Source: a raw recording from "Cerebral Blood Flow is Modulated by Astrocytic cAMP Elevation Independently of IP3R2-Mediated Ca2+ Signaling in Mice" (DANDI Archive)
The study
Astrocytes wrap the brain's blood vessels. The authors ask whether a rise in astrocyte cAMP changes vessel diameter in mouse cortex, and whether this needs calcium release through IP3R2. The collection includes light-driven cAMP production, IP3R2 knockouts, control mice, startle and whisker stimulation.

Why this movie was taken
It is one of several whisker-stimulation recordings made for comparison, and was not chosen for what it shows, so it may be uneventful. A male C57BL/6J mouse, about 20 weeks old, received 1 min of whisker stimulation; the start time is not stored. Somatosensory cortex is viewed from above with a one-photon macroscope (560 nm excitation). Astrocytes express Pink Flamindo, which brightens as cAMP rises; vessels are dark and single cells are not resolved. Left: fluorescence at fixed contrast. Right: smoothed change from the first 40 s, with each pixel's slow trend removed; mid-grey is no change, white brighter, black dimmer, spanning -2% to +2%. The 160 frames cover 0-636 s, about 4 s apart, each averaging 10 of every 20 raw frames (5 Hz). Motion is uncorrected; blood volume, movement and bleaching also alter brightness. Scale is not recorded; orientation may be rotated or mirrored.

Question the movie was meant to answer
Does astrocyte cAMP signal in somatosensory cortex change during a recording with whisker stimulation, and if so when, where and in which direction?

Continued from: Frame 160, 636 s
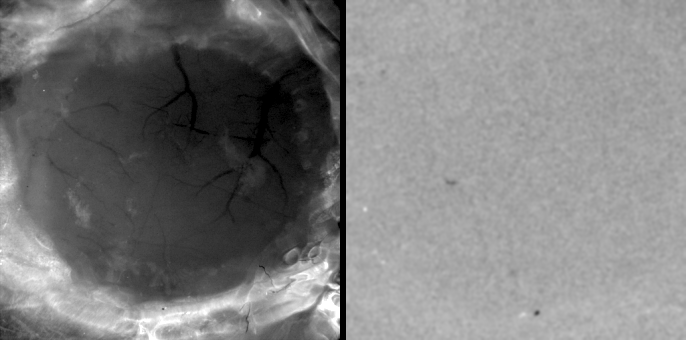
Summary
Cortical astrocytes form a sheet whose endfeet wrap the vessels. In other work, noradrenaline raises their cAMP slowly, peaking after about 30 s [PMC6981284], while whisker stimulation raises blood volume and oxygenation in barrel cortex within seconds [PMC4517464].

Here the astrocyte sheet showed no cAMP response separable from drift. Pink Flamindo stayed about 0.5% high from 76 to 120 s, peaked again near 172, 256, 300, 380, 476, 580 and 628 s, and dipped near 288, 400 and 460 s. The bone or cement rim followed all of this, so lamp or detection fluctuation is likeliest.

A small vascular response probably did occur. The lower central cortex dimmed by roughly a tenth of a percent at 68 s and recovered by about 120 s. Thick veins were slightly brighter at 72-92 s and slightly darker at 128-148 s. This fits hyperaemia followed by an undershoot.

The raw fluorescence fell by some 5-8% in cortex and rim alike, probably bleaching. The right-hand vein seems to widen and merge with its surroundings because the fading tissue reaches the display's black limit; a neighbouring vein keeps its width.

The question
The movie gives a partial answer: no clear astrocyte cAMP change. Cortical fluorescence stayed within about 0.15% of the rim's change at every moment, and no barrel-sized brightening or perivascular halo appeared.

Stimulation probably ran from about 64-68 s to 125 s. The start is not stored, but all five other recordings examined also change at 64-68 s. Where a dim patch is clear, it lasts about 30 s, 1 min or 2 min, roughly matching the stimulation given. In this movie the signs are weak, and a 30 s recording of the same mouse shows brighter veins but not the same patch.

The 76-120 s plateau has the right timing for a response, and similar whole-field rises occur in most of the others. It is equal over the rim and in dim and bright areas, so it is not evidence of cAMP. The movie cannot exclude a small or slow cAMP change: detrending may remove it, and blood absorption could cancel it. It does not show that whisker stimulation leaves astrocyte cAMP unchanged.

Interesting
1. Lower central dimming with brighter veins from 68-72 s, then darker veins at 128-148 s. Functional hyperaemia and its undershoot would do this; a small local cAMP fall could add to the dimming but not explain the veins. Confidence is moderate, helped by the other recordings. Test with two-wavelength reflectance and a cAMP-insensitive reporter.

2. The whole-field plateau at 76-120 s. Illumination or detection gain altered by the stimulation apparatus could do this; so could chance fluctuation. An arousal-driven cAMP rise should spare the rim. Confidence that it is shared is high, its cause unknown. Test with a lamp monitor, a fluorescent standard in the field and logged stimulus times.

3. A short mid-left feature darkened by slightly under 1% in the first 30 s, stayed dark to about 270 s and recovered by about 320 s. It did not follow the stimulation. A fine vessel segment with slowly changing blood content could do this; so could a small particle. The change is fairly certain, its cause is not. The later return of the streak in the change map comes from trend removal. Test with two-photon imaging of a plasma dye there.

